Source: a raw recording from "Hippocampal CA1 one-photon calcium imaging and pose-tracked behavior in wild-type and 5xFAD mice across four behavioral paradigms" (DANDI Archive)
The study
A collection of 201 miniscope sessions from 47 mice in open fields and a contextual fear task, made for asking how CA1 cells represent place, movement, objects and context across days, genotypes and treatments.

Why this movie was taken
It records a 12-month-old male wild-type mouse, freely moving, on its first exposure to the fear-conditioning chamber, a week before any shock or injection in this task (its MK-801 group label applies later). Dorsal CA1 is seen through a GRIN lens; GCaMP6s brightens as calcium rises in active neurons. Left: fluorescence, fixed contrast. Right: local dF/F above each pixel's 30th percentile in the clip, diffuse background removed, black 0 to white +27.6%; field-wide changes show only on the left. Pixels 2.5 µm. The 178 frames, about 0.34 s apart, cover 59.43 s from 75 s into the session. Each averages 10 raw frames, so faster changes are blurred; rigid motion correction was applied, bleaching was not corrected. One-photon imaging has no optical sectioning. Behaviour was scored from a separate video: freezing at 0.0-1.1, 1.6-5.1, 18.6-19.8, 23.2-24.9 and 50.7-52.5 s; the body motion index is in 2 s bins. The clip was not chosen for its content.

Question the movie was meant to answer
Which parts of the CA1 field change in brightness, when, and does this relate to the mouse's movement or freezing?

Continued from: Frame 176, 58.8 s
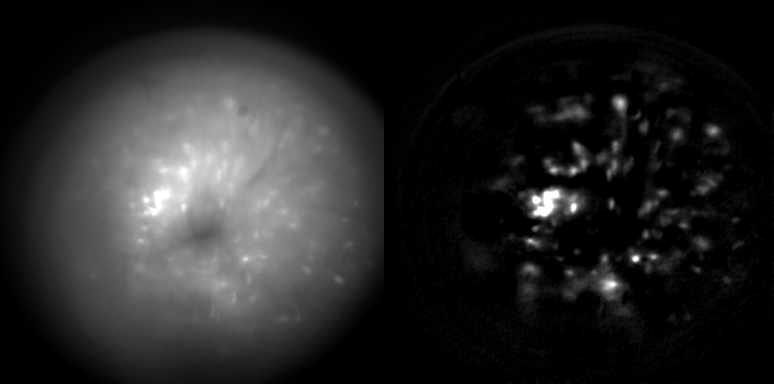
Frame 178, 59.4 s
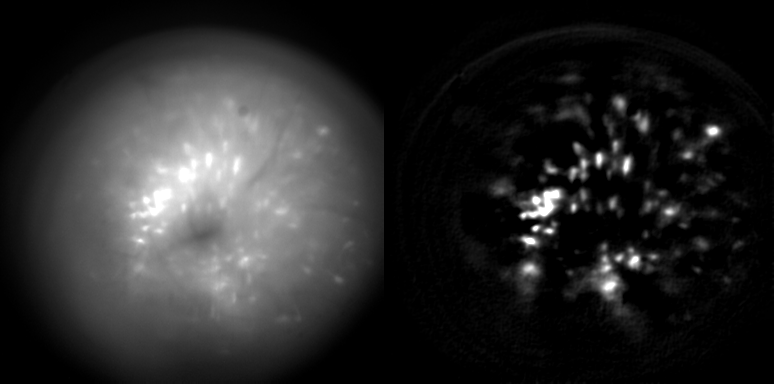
CA1 ends the clip by recruiting more cells around the active near-flank cluster, about seven seconds after the last scored freezing and during movement (motion index 385). Two separated cells above the dark area go from faint at 58.8 s to strong by 59.1 s and stay bright at 59.4 s. Both are distinct in the raw fluorescence, which favours bursts. The cell beyond the vessel saturates over the same step, while sources below the near-flank cluster brighten and small neighbours join the compact far-side cell. The cluster stays saturated, but the cell between it and the dark area dims, so the rise is not uniform. The onsets at 58.8-59.4 s are more synchronous than expected if each cell's events were shifted at random.

Shared excitatory input or reduced inhibition could recruit such scattered cells. The diffuse light rises by about 5% with them, and the near-flank raw signal is clipped, so haze may exaggerate the fused spread.

Across the clip, shifting cell groups switch on both during and outside freezing, with no clear difference in rate. The diffuse whole-field light behaves differently: it is lower in scored freezing and rises in most periods of movement. Position is not recorded here, so place cannot be separated from movement.

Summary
CA1 pyramidal cells combine CA3, entorhinal and inhibitory input, and GCaMP6s reports their recent firing as calcium that rises quickly and clears over a second or more. Throughout this minute, small groups of cells took turns while other cells stayed silent or persistently bright. Several separated cells brightened together at 1.7-2.4 s, during freezing, and others at 16.5-16.8 s, before the next bout. New cells joined at 18.8-20.5 s, and activity then spread around the dark area. A cluster above the dark area fired at 29.2 s, a cell below it stayed bright around 30.6-31.6 s, and another above fired strongly at 33.9 s. Activity mostly ran down until about 38 s, then shifted to the near flank by 44-46 s. Two neighbours above the dark area restarted at 51.0 and 52.0 s, both within freezing. From 57.1 to 59.4 s, near-flank cells built the most concentrated activation, bright enough to clip the raw fluorescence. Staggered onsets, differing decays and tissue that shifts less than about 1 µm favour firing over displacement; focus changes cannot be fully excluded.

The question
The movie answers this in two parts. Compact sources change around the dark area, on both flanks and beside the vessel, at most times, with no consistent link to behaviour: detected onsets came at 3.4 per second in freezing and 4.1 outside it, a difference that chance placement of the bouts often matches, and their number did not follow the motion index (rank correlation 0.14). Cells switch on during bouts (2.0, 18.8, 24.2-24.8, 51.0-52.0 s) and outside them (16.8, 33.9, 46.7 s).

The diffuse light of the whole field does relate to movement. It averages about 7% lower in scored freezing, dims within three of the five bouts, rises when movement resumes after 5, 25, 37 and 53 s, and follows the motion index in 2 s bins (rank correlation about 0.7), with a similarly strong match about 2 s later. Five other recordings from this dataset show the same sign (0.48 to 0.84). It is not the whole story: the field also peaks at 16.8 s with little movement. With one minute of slowly varying data the statistical support within this clip is modest, and without position, place cannot be separated from movement.

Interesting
The field brightens with movement while somatic onsets do not clearly follow. This could mean that neuropil, deeper cells or astrocytes, which CAG-driven vectors also label in striatum [PMC9702554], carry a state signal. Other CA1 imaging found more calcium events in running than in quiet wakefulness [PMC6435325]. I am fairly confident of the association, less of its source, because light from all depths mixes and focus or haemodynamics could contribute. A calcium-insensitive reference and neuron-restricted sensor would test it.

Near-flank neighbours became active in steps at 57.1-59.4 s, and onsets at 58.8-59.4 s were more synchronous than in shuffled traces. This could mean locally shared input or reduced inhibition. I am fairly confident that several cells fired, but not that they are functionally clustered, because scattered light and neuropil can fuse them. Two-photon imaging would test whether correlation falls with distance. The smaller near-synchronous groups at 16.5-16.8 and 46.7-47.0 s were not clearly beyond shuffled expectation.

Two neighbours above the dark area reversed order: lower first at 48.4-49.0 s, upper first at 51.0-52.0 s. This could reflect flexible recruitment or different inputs. The order looks clear, but two events are few. Aligning many events to position and ripples would test it.

